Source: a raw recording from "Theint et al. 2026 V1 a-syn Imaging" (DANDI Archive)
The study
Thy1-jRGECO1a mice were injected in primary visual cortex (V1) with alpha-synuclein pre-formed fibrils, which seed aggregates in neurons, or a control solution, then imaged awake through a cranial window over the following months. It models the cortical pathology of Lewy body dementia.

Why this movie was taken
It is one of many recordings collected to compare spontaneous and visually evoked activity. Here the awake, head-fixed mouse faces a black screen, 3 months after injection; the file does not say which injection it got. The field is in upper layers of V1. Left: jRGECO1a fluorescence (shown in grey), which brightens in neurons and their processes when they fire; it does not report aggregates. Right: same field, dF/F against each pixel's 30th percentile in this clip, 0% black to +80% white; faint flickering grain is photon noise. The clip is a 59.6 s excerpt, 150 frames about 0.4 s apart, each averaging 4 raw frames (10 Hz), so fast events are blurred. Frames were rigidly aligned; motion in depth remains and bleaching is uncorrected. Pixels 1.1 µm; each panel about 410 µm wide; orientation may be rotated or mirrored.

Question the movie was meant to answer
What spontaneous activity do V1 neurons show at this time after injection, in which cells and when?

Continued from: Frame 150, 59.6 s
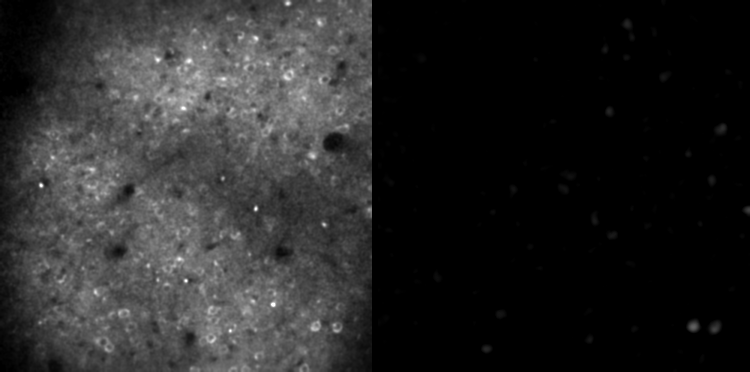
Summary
Upper-layer V1 neurons, probably mostly layer 2/3 pyramidal cells, spike in response to recurrent, long-range and arousal-related input. Each burst lets calcium in, brightening jRGECO1a in the soma; summed activity in axons and dendrites brightens the neuropil. Over the minute the network alternated between near quiet, isolated firing and brief group events. Scattered somata were active at 0.0 s, and groups peaked at 4.8, 9.6, 12.4, 14.4, 18.8, 20.0, 34.8, 41.6 and 58.8 s, with changing, partly overlapping membership and no travelling front. Neuropil and somata usually rose together. Some events favoured one part of the field: upper at 12.4 s, lower at 34.8 s, left at 51.2 s. Single neurons fired strongly between them, notably at 28.0, 32.0, 34.0–34.4 and 43.6 s. The deepest quiets came at 3.2, 27.2–28.4, 38.8, 45.6, 56.4 and 59.6 s. Movement smeared cells around 4.4–5.2, 14.8 and 35.2–35.6 s, near group events, and a small depth shift probably exaggerated the drop at 13.2 s. Most other sudden losses are no faster than the sensor's own decay (half in about 110–180 ms in other Thy1-jRGECO1a mice; PMC6181368).

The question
Partly answered. Spontaneous activity three months after injection is sparse and intermittent: scattered somata fire singly or in changing groups, sometimes with field-wide neuropil rises of about 10%. The clearest evidence is the group at 4.8 s, the separate active somata at 0.0 s, and strong firing against calm or low neuropil at 28.0 and 32.0 s. The far-left and upper-left cells were recruited repeatedly. Exact timing is less certain because frames average 0.4 s, and smearing makes 5.2 and 35.2–35.6 s unreliable for single cells. Cell types are unverified. Three-month recordings from two other mice, also of unknown treatment, show a similar mix, with about four to six cell-sized signals above 30% per frame against about five here, so nothing marks this mouse as unusual. With no treatment identity, control or behavioural record, the movie cannot show an alpha-synuclein effect.

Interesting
1. Neuropil can rise broadly while few somata respond (8.4, 26.4, 50.0 s). Inhibition may hold these cells below threshold during widespread input. Moderately sure of the pattern, since puncta hold nearly steady at 8.4 s; unsure of the cause, as out-of-plane signal could contribute. Test with multi-plane imaging, pupil and running records, and separate axonal and interneuron sensors.

2. Single neurons burst strongly during low or calm neuropil (28.0, 32.0, 34.0–34.4 s), and the 34.0 s cell had also fired around 28 s. This could be ordinary sparse coding or local hyperexcitability. In another fibril model, nine months after striatal seeding, somatosensory layer 2/3 neurons were more active and more responsive to whisking (PMC8643497). Fairly sure the events are calcium; unsure of their meaning. Compare burst rates between fibril and control mice, with targeted recordings, then stain the same cells for phosphorylated alpha-synuclein.

3. Intense small puncta persist from 0.0 to 59.6 s without the somata's activity. They are probably sensor in lysosomes: jRGECO1a puncta co-localise with LAMP-1 in mouse V1 (PMC4846379), and the sensor accumulates in lysosomes in Thy1-jRGECO1a lines too (PMC6181368). Such puncta need not reflect disease, and lipofuscin is not excluded. Sure of their persistence, less sure of their identity. Test with spectral imaging and LAMP1 staining in fibril and control mice.

